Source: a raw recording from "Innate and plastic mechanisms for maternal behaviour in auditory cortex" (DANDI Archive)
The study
The authors image calcium in excitatory or inhibitory neurons of the auditory cortex of female mice while playing pure tones, recorded pup distress calls, or calls morphed to be faster or slower. Virgin females are co-housed with a mother and litter and tested for pup retrieval every 12 hours. The collection was made to compare cortical responses before and after retrieval begins.

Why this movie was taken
It samples inhibitory neurons in virgin female NV106 (C57BL/6), 24 h after she first retrieved pups, while calls with changed inter-syllable intervals were played. Sound times are not stored. One grey panel, in vivo two-photon imaging; the calcium indicator is not named, and a cell brightens as calcium rises with firing. The clip is 228 frames, about 0.26 s apart, 0 to 58.11 s, an excerpt (raw frames 346-579 of 1220). A centred 7-frame running mean (1.8 s) and slight spatial smoothing blur brief events; fine flicker is photon noise. Contrast is fixed; motion and bleaching are uncorrected. Scale is not recorded; the view may be rotated or mirrored.

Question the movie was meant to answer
Do inhibitory neurons in this female's auditory cortex respond to pup calls of altered tempo, and if so, which cells and how?

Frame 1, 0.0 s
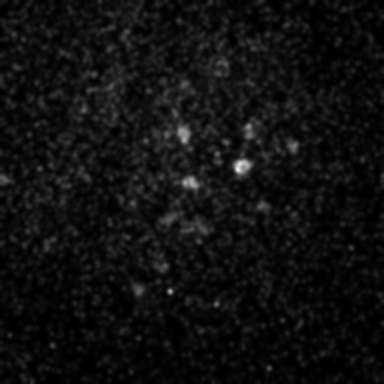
This is a patch of auditory cortex in a living female mouse, with a calcium indicator in its inhibitory neurons. In mouse cortex generally, these GABA-releasing cells are a minority, roughly a fifth or fewer of the neurons. They receive thalamic and local excitatory input and shape how strongly, how selectively and when their excitatory neighbours fire. Firing opens voltage-gated calcium channels, so a soma brightens quickly and fades over about a second or more as calcium is cleared. Pup calls are trains of syllables, and changing the gaps between them tests whether these cells follow the natural rhythm, a day after this female began retrieving.

At the start, about a dozen somata stand out sparsely from a dim background, as expected for a minority population. The brightest is a ring with a darker centre, probably cytoplasmic indicator excluded from the nucleus; a much fainter ring lies farther off. Two neighbours of the bright cell are moderately bright, and one appears to have a short process, perhaps a dendrite. A single frame cannot separate high resting calcium or recent firing from strong indicator expression or better focus, so this is a baseline. Without sound times, any later rise can only be called activity during the playback session.

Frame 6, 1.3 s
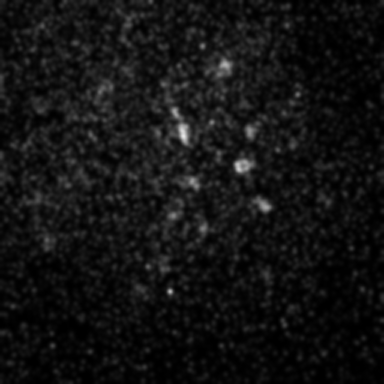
The inhibitory network's fine processes are probably gaining calcium together while its cell bodies diverge. Within about a second, the diffuse signal between the somata, which should come from dendrites and axons of labelled inhibitory cells, rises by roughly a quarter. The elongated cell brightens along both soma and process, which strengthens the reading that the process is a proximal dendrite of that cell. Calcium entering as spikes back-propagate, or through synaptic input, could light both parts. The faint, distant ring and a cell on the far side of the brightest cell also gain signal, whereas the other moderately bright neighbour and two dimmer cells fade, and the brightest ring weakens slightly.

Such mixed somatic changes argue against a uniform change in illumination. A broad excitatory or arousal-related input that makes only some cells spike would explain both the shared background and the differing somata. A small axial movement of the brain, bringing some cells into focus and others out, could also contribute. Whether the risers decay again in place would help decide; a link to a call cannot be tested here.

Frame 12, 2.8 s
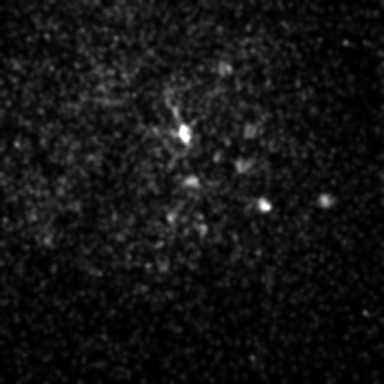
At least three inhibitory cells now carry much more calcium signal. The elongated cell and the cell on the far side of the fading ring climb steadily to become the brightest, and an isolated soma beyond them, barely detectable before, emerges and keeps rising. A fourth, below the elongated cell, gains modestly. The diffuse signal of the surrounding inhibitory processes stays about a third above its starting level, so these cells are rising within a wider activation. Averaging spreads even an abrupt onset over about 1.8 s, so the ramps may hide short, nearly synchronous bursts. Shared sound-driven excitation, arousal or, between some interneurons, electrical coupling could recruit such a subset.

The elongated cell's process lengthens into view and thinner branches appear around its soma, as expected if calcium rises in its proximal dendrites.

Meanwhile the ring cell dims by about half, its upper neighbour fades slightly, and the distant ring fades after a peak near 2 s. Clearance after earlier firing would explain this, and so would inhibition from the newly active cells. The ring's dark centre is no longer distinct, but at this brightness photon noise alone could hide it, so its outline says little about focus.

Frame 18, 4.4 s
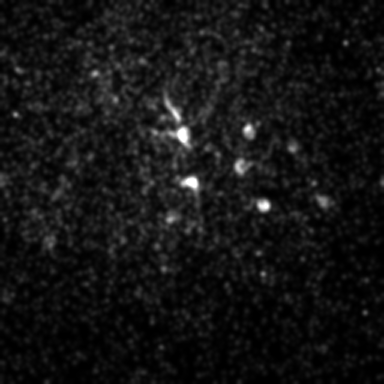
The set of active inhibitory cells is changing. The wedge-shaped cell below the elongated one takes up calcium most clearly, more than doubling its signal between about 3.1 and 4.6 s to join the brightest; a thin process, perhaps its dendrite, becomes faintly visible. The ring cell's upper neighbour roughly doubles from about 3.3 s, the ring itself recovers more slowly, and a faint soma to the side emerges. The isolated soma eases and the distant ring nearly vanishes. Successive recruitment of interneurons by a shared input, or by excitatory cells that are not labelled here, would give such a staggered sequence while the diffuse background stays high.

The elongated cell's upper and side dendrites roughly double their signal while its soma is already near the display limit, so calcium is probably still building in the arbor as spikes or synaptic inputs continue. The finer lower branches are no longer distinct, but they were close to the noise.

The tissue drifts sideways by about a tenth of a soma width over these seconds, and an accompanying depth shift could add to the exchange. Once that drift is allowed for, the main somata keep their outlines within photon noise, so focus need not be the main cause.

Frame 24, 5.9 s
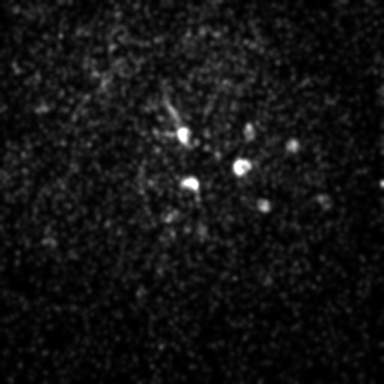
The ring cell is now probably taking up calcium as it fires. Its cytoplasm brightens gradually at first, then faster from about 5.1 s, until it rivals the elongated and wedge-shaped cells. The dark, nucleus-like centre persists while the rim fills in. The soma to the side rises over the same period and a soma at the field edge gains modestly, so a small subset may share a drive.

Meanwhile the cell beyond the ring fades steadily with its round outline intact, as expected if calcium is being cleared after firing has slowed. This is the in-place decay I was looking for, and it makes activity somewhat more likely for this cell. The diffuse signal of the surrounding processes stays high, so the wider activation has not ended; individual interneurons are entering and leaving it at different times.

The elongated cell's upper dendrite loses about half its signal and its side process less, although its soma stays bright. Thin processes clear calcium faster than a soma because they have more membrane for their volume, so firing may be easing. A near-saturated soma could hide a parallel fall.

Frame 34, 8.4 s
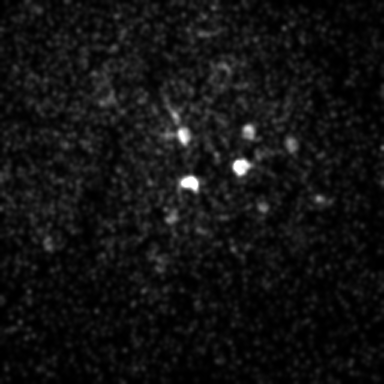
The ring cell probably keeps firing: its calcium signal rises until about 7 s and then stays high, with a short stub, perhaps the base of a dendrite, showing on one side. Its nucleus-like centre is now hidden because most of the soma exceeds the display limit, so the plateau may conceal further change. The wedge-shaped cell climbs too, and the ring's upper neighbour gains about 40%. The isolated soma also recovers briefly, peaking near 7.7 s, and a faint ring, probably the distant cell, reappears from about 7.2 s.

The cell beyond the ring keeps fading in place. Its decline has lasted about 4 s, long for clearance after one brief burst, so firing may be tapering. The elongated cell's soma finally dims slightly after its dendrites, consistent with slower somatic clearance. The edge soma fades while these others rise.

The diffuse background holds until nearly 8 s and then begins to fall, so the wider activation of inhibitory processes is probably ending while the ring and wedge-shaped cells remain loaded with calcium. Interneurons evidently differ in how long they fire or how slowly they clear calcium after a common input.

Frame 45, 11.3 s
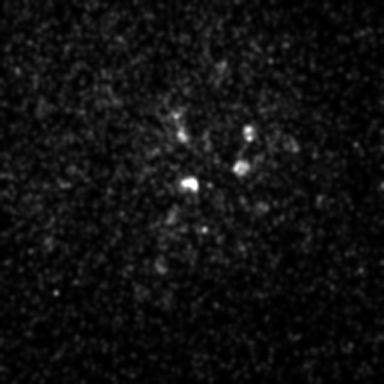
Calcium is probably now clearing from many inhibitory cells and their processes as a long episode of activity ends. The diffuse background falls back to about its starting level by 10 s. The elongated soma, already slightly dimmer, loses nearly half its signal by about 10 s, and its upper and side dendrites fade with it, the side process to almost nothing. The isolated soma and the side soma also decline. The ring cell stays bright longer, then falls steeply from about 10.2 s, its cytoplasm looking patchy again as it drops below the display limit.

Staggered falls fit firing that ends at different times in each cell, or different rates of clearance. Parvalbumin, where present, buffers calcium and could shape such differences, but the subtypes here are unknown.

The elongated cell's dendrite seems to end in a fork, and the ring's upper neighbour shows two bright spots from about 9.7 s. At these low signals photon noise can produce such detail, so neither shows that the plane has moved. The upper neighbour keeps its overall signal and the wedge-shaped cell stays near the display limit, through sustained firing or strong labelling.

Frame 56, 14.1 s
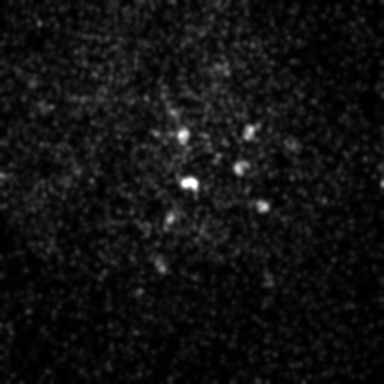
A second episode of shared activity is probably starting. The diffuse signal of the inhibitory processes, low until about 13 s, climbs by more than a tenth by 14.1 s. The elongated cell, the ring cell and its upper neighbour, which had fallen to a low near 12.8 s, begin to recover with it, and the elongated cell's dendrites regain signal. Shared synaptic drive to the network would explain a background and several somata turning upward within about a second.

The cell beyond the ring leads them. After its long fade it rises from about 12.3 s, keeping its round outline, and nearly triples by 14.1 s. A fall and a second rise in the same place make renewed firing plausible.

The outermost soma below the wedge-shaped cell behaves differently: it peaks near 12.5 s, when the others are low, and then fades. It may receive other input, or may have been inhibited as the group became active. The wedge-shaped cell stays near the display limit without a clear step, which argues against brighter illumination. The ring looks like an open crescent and its neighbour like a cell with a projection, but such detail is within photon noise here.

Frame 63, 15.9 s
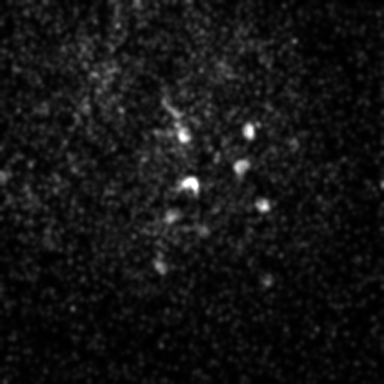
Inhibitory neurons are probably being driven together. The diffuse signal between somata peaks near 15.5 s, more than a quarter above its level at 13 s. The rise is widespread across the labelled tissue but slight along its dim lower margin, as activity spreading through many dendrites and axons would be. In mouse visual cortex, neuropil signals follow stimuli more reliably than neighbouring somata do (PMC5519560), so a clear shared background with uneven somata is not unusual.

The ring cell and its upper neighbour both brighten, reaching peaks between about 15 and 16 s. The side soma, the soma below the wedge-shaped cell and a faint soma farther beyond the ring also emerge. The elongated cell gains little, while its upper dendrite strengthens and by 15.4 s runs almost continuously into the soma; synaptic or back-propagated calcium could do this. The cell beyond the ring, which rose first, mostly holds.

The wedge-shaped cell does not share the rise, though its bright areas remain near the display limit. Its lack of a matching step, and the somata staying in place, make a common calcium rise more likely than a change in illumination. A sound, arousal or movement could be the trigger; sound times are not available to choose.

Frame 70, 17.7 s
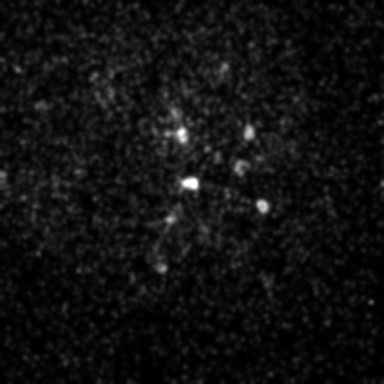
The shared episode is ending, and calcium is probably clearing from the inhibitory processes and from some of the somata. The diffuse background loses most of its gain by 17.7 s. The ring cell fades over the same time by about a third, and its upper neighbour, slower to turn, dims after about 16.4 s. The side soma drops back as well. This nearly common fall follows their nearly common rise, so the ring cell, its upper neighbour and the surrounding processes probably took part in the same event.

The cell beyond the ring and the elongated soma do not follow: both hold a high signal through 17.7 s. Longer firing, slower extrusion of calcium or stronger buffering could keep them bright after the input has passed.

The elongated cell's upper dendrite fades while its soma holds, as expected if its thin branches clear calcium sooner; the side process stays bright a little longer, to about 17.2 s, before it too weakens. Branch-specific synaptic input could add to that difference. The ring's dark centre shows again as its cytoplasm dims. The wedge-shaped cell stays near the display limit, with no clear change in calcium.

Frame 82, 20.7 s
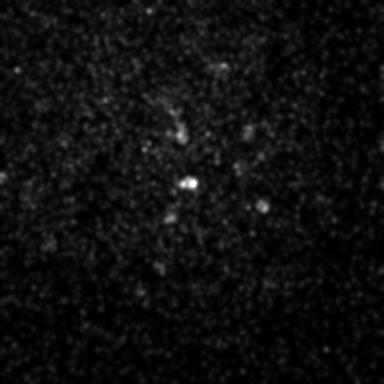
Calcium is probably falling across most of the visible inhibitory cells, in a staggered order. The ring cell fades first and is only a faint patch by about 19.2 s. The cell beyond the ring dims over the same period but keeps its round outline, so its second period of high signal is ending in place, as clearance after reduced firing would predict. The ring's upper neighbour and the elongated soma hold until about 19 s, and each then loses roughly a third or more of its signal. The diffuse background is by now low and still slipping, so this is the tail of the earlier shared episode: the processes cleared first and the largest somata last.

The distant ring is an exception, rising modestly to about 19.2 s, so not every cell shares the decline. The elongated cell's dendrites are faint, and their apparent thinning is no more than the noise allows.

The wedge-shaped cell also eases, though it remains the brightest. Bleaching alone should not produce such staggered losses. A plane leaving several somata could mimic a fall in firing, but the preceding fall of the diffuse signal and the unchanged soma positions favour activity that has ended.

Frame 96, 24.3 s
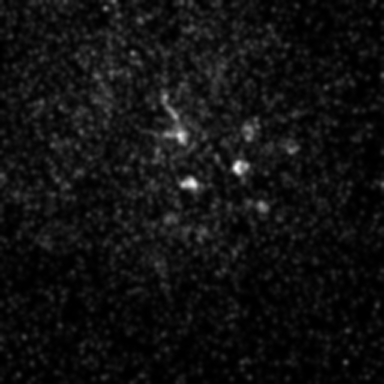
A further shared episode is beginning, and the ring cell is probably firing strongly in it. The diffuse signal of inhibitory processes, lowest near 22 s, climbs by about a fifth by 24.3 s, some 9-10 s after the previous shared rise began. The ring cell, barely visible until about 22.5 s, re-emerges near 23 s and climbs more than fourfold to become one of the brightest cells, with a bright cytoplasmic rim around its nucleus-like centre. The 1.8 s averaging could hide a sharper onset. The side soma reappears with it, and the upper neighbour gains slightly.

The elongated cell's upper dendrite more than doubles from about 22.5 s and its side process strengthens from near 23 s, while its soma gains only about a quarter. Synaptic calcium arriving in the arbor with few spikes at the soma would look like this; a shift in focus along the branches is also possible.

The cell beyond the ring barely changes and the wedge-shaped cell does not brighten. The somata keep their positions, so the recovery is selective: the ring and side cells take part strongly, others little or not at all.

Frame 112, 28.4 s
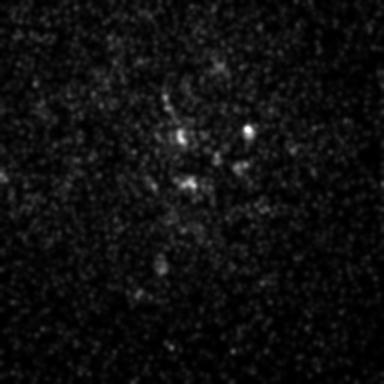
The ring cell is probably clearing calcium as its upper neighbour takes it up. The ring cell peaks just after 24.3 s and has lost about half its signal by 26.4 s. Over the same period the neighbour doubles, and by 27.1 s it is among the brightest cells and stays so. Firing could pass from one interneuron to the other if the ring cell inhibited its neighbour and then released it, or if the two receive the same input at different delays; one exchange cannot separate these.

The diffuse background peaks near 25.3 s and then declines, so the ring cell follows the shared episode while its neighbour outlasts it. The elongated cell's dendrites also lose signal, the side process first, while its soma stays bright. That again suggests that thin branches clear before the soma.

The cell beyond the ring fades after about 26.4 s, and the wedge-shaped cell dims to its lowest level since its early rise. Two faint somata, far above and far below the main group, gain signal as these cells lose it. Opposite changes could reflect inhibition between cells or a small change in depth, but the soma outlines, including the patchy wedge, give no clear sign of the latter.

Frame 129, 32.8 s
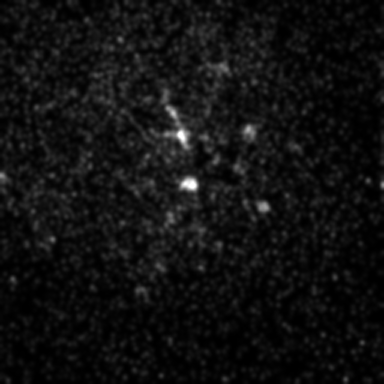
The wedge-shaped cell is probably taking up calcium again. It roughly doubles its signal from about 29.2 s, first looking brighter on one side, then filling into a compact dome near the display limit by 30.7 s, and stays high until about 32 s, easing slightly by 32.8 s. Renewed firing fits this fast rise and plateau. The surrounding diffuse signal barely moves at first, so this cell is acting on its own rather than in a shared episode.

The elongated cell's branches and soma follow different courses. Its side process brightens sharply to about 30.7 s and then weakens, its upper dendrite strengthens from about 30.5 s, and the soma rises only gradually. Separate synaptic inputs to the two branches could do this, though a small tilt of the plane is also possible. By 32.8 s a faint, long process, perhaps the same branch's continuation or a passing axon, extends beyond the side process.

The ring cell's upper neighbour loses nearly half its signal between 30 and 32 s, as clearance would produce, and the ring cell fades further. The cell beyond the ring rises slowly from about 29 s and faster after 32 s, as the diffuse background also begins to climb.

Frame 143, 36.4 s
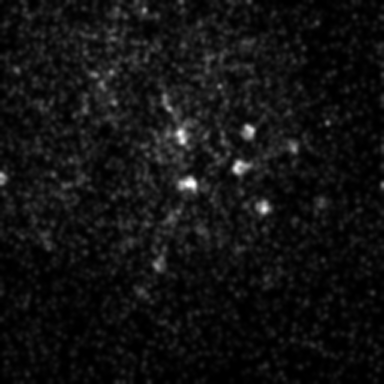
The inhibitory network is probably entering another shared episode, with the ring cell prominent in it. The diffuse signal of the processes, already raised at 33-34 s, climbs further to 36.4 s. The ring cell, barely visible at 33.3 s, brightens steadily from 34.0 s and about triples, with a short stub, perhaps a dendrite base. The side soma rises with it, the upper neighbour follows more weakly, and the lower soma and the isolated distant soma emerge by 36.4 s. The cell beyond the ring had recovered by 33.3 s and stays fairly bright. Since the ring cell and its neighbour rise together here, they are not locked in the exchange of firing suggested at 28.4 s.

Shared excitation could recruit this cluster. Not every cell joins: the distant ring above the group vanishes over the same period, and the wedge-shaped cell gradually loses signal after its own peak.

The elongated soma peaks near 33.8 s and then declines, while its upper dendrite and side process fade from about 33-34 s. Its earlier turn suggests that it was driven with the first part of this rise and is already clearing calcium. A moving plane could contribute to the opposite changes.

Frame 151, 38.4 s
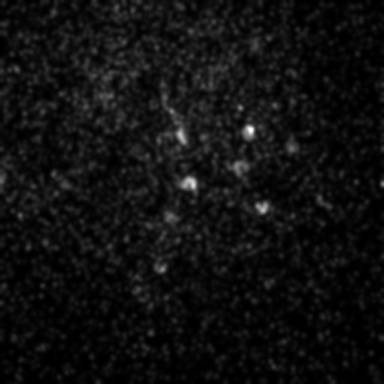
Calcium is probably clearing from most of the main inhibitory cells and from the network of processes as the shared episode ends. The ring cell starts losing signal by 37.1 s and has lost nearly half by 38.4 s, with its dark, nucleus-like centre showing again inside a faint rim. The wedge-shaped cell, the cell beyond the ring and the elongated soma decline over the same two seconds, and the diffuse background, near its peak until about 37.5 s, turns downward with them. A shared input that stops would produce such a nearly common fall.

The ring's upper neighbour is the exception. It stays among the brightest cells, with at most a slight further gain near 37.6 s that is little larger than the noise. This is not the clear exchange seen near 27 s: the ring cell falls with the group, and the neighbour simply outlasts it, through longer firing or slower clearance.

The wedge looks like an arch, the cell beyond the ring appears notched and the lower soma resembles a small cup. Weaker cytoplasmic signal around dark nuclei would reveal such shapes, and photon noise adds to them, so they do not require a new plane of section.

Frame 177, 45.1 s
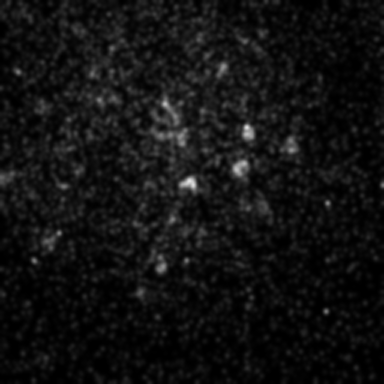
After a quiet stretch, the inhibitory network is probably being activated again. The diffuse signal between the somata falls to a low near 42.5 s and then climbs by about 30% by 45.1 s. The ring cell, faint until about 41.7 s, shows a closed rim around a dark, nucleus-like centre by 42.8 s, then more than doubles between about 44.0 and 45.1 s with that outline largely kept. The side soma, the lower soma and a soma at the far edge of the labelled patch brighten over the same seconds, and the upper neighbour, after a dip near 44.5 s, turns upward too. Shared drive that recruits many cells and their processes is the simplest reading.

The elongated cell shows the contrast between branches and soma clearly. Its soma drops steeply after 40.7 s and has recovered little by 45.1 s, yet its upper dendrite nearly doubles and its side process strengthens from about 44 s. Synaptic input may be reaching the arbor before the soma fires much; a shift in focus could look similar.

The cell beyond the ring does not join. It fades after 40.7 s and stays dim, as clearance or inhibition would produce. The wedge-shaped cell holds nearly steady.

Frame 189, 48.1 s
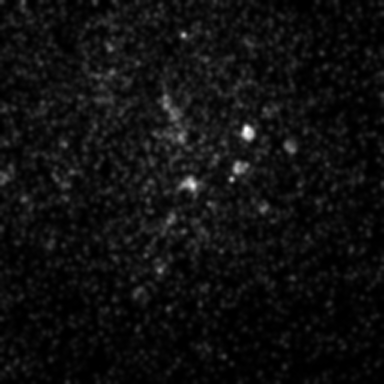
The shared episode reaches its height and passes. The diffuse background peaks near 46 s and has lost most of its gain by 48.1 s. The side soma and the elongated soma peak within about half a second of it, and the ring cell peaks near 46.4 s; each then loses at least about 40% of its signal. The elongated cell's upper dendrite rises and falls with its soma. Many inhibitory cells and their processes therefore probably received the same drive and cleared calcium as it ended.

The ring's upper neighbour takes part later and longer: it doubles from its dip near 44.5 s, peaks about a second after the ring cell, near 47.4 s, and is still bright at 48.1 s. Since both rise and both begin to fall, this is a delayed response rather than an exchange of firing between the pair. Different inputs, or a brief inhibition of the neighbour by earlier-firing cells, could set that delay.

The wedge-shaped cell changes only modestly and the cell beyond the ring stays dim, so participation remains selective. The patchy ring remnant and the hazy dendrite at 48.1 s look as weak signals do near the noise and do not by themselves show a moved plane.

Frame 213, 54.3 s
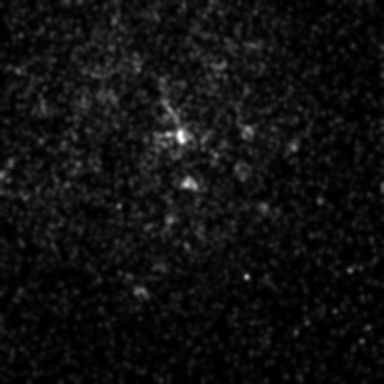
The elongated cell is probably taking up calcium. Its soma about doubles from 48.1 s to a peak near 51 s, dips near 52.2 s, then climbs again to become the brightest cell by 54.3 s. Its dendrites do not follow the first climb: the upper one keeps fading until about 52 s and the side process changes little. They do gain with the second climb, when the upper dendrite sharpens and the side process brightens beside the soma. Spikes spreading into the arbor would explain the second rise. The first may reflect firing that loaded mainly the soma, or a small change in focus.

The ring's upper neighbour loses much of its signal by 49.2 s and ends as a faint ring around a nucleus-like centre. The ring cell fades to a pale disc, so both are probably clearing calcium. The side soma peaks near 51 s and then dims, the wedge-shaped cell dips near 50 s before recovering partly, and a distant lower soma emerges near 53 s.

The diffuse background stays low until about 52.5 s, so these single-cell events occur between shared episodes; it then begins to climb with the elongated cell's second rise.

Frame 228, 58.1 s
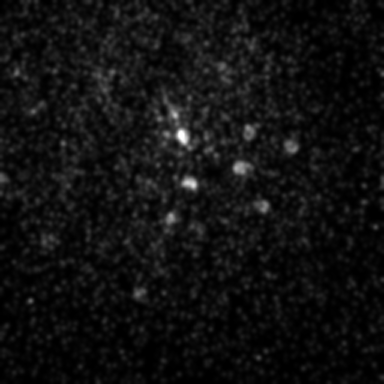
The clip closes in another shared episode of inhibitory activity, in which the ring cell is probably taking up calcium again. The diffuse signal of the processes peaks near 56.5 s, more than a quarter above its level at 52 s. The ring cell dips until 55.6 s, regains a closed rim by 56.3 s, then fills in by 57.3 s and ends about three times brighter, with a short stub. The cell beyond the ring and the soma below the wedge-shaped cell about double over these seconds, and the side soma brightens from about 56.5 s. The ring's upper neighbour gains only slightly. Shared excitation fits several somata and the surrounding processes rising within two or three seconds.

The elongated cell departs from this pattern: its soma dips near 56 s just as its upper dendrite peaks, and by 58.1 s the soma is again the brightest while its side process has weakened. Dendritic input that precedes somatic firing could produce that order; a change in focus could too.

The wedge-shaped cell gains modestly. The group event is better supported than any single cell's response, but without sound times no cell can be called responsive to call tempo.

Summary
Inhibitory neurons restrain and time the firing of their excitatory neighbours, and firing brightens each soma as calcium enters. Over 58 s about a dozen sparse cells fluctuated, within a repeated event that involved the whole labelled network. The diffuse signal between somata, which should come from inhibitory dendrites and axons, rose by roughly a quarter to a third and fell again six times: an early, long episode (about 1-8 s), then peaks near 15.5, 25, 37, 46 and 56.5 s. Cells took part unequally. The ring cell peaked near 7, 15.5, 25, 36 and 46 s and was rising again at the end; the side soma often rose with it, and its upper neighbour joined some episodes and usually outlasted them. The wedge-shaped cell stayed bright and had its own rise at 29-32 s, outside the shared pattern, which argues against changing illumination. The elongated cell's dendrites often rose with the background when its soma did not. The main somata kept nearly the same lateral positions, and their outlines and the main dendrites varied little beyond what photon noise would produce, so little in the shapes shows that the focal plane moved. A modest defocus would not have been detected, however, and could still alter single cells' brightness.

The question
The movie does not answer it, but it shows more than scattered activity. Inhibitory processes and a subset of somata rose together roughly every 10 s. In another tempo recording from this female, shared rises recur at about 10.2 s (40 frames), and a pre-retrieval recording from a second female shows peaks on the same 40-frame cycle, at a similar point in the frame count. A third recording from this female hints at it; two from other females do not show it. Such agreement suggests a response tied to repeated trials, though movement or arousal at each trial would look the same. The best candidate for a responsive cell is the ring cell, followed by the side soma and, less consistently, the upper neighbour; the wedge-shaped cell is the clearest non-participant. Without sound times, no rise can be assigned to a call or a tempo, and the 1.8 s averaging hides responses to single syllables.

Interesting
1. The shared rises are the main finding. After 12 s, a 40-frame cycle accounts for about 65% of the ring cell's variation, but over fewer than five cycles. In mouse visual cortex, neuropil follows stimuli more reliably than single somata (PMC5519560), and locomotion raises interneuron activity (PMC5030095), so sound and movement both fit. Vessel-diameter rhythms fall in the same range (0.05-0.25 Hz, PMC12361817), but should not keep the same frame count across recordings. Moderate confidence in trial locking, low in its cause. Test: align whole-recording traces to sound onset, tempo and running.

2. The ring cell and its upper neighbour clearly exchanged brightness only near 25-27 s. At 36.4 s both were bright, and near 46-47 s both rose, the neighbour peaking about a second later. Different response latencies are likelier than mutual inhibition. Test: unaveraged traces over many trials, then paired recording.

3. The wedge-shaped cell stayed bright for most of the clip and did not follow the shared episodes. It could fire tonically, as some fast-spiking interneurons do, or simply express much indicator. I am confident of the brightness, not its cause. Test: unclipped raw traces, cell-attached recording and subtype staining.

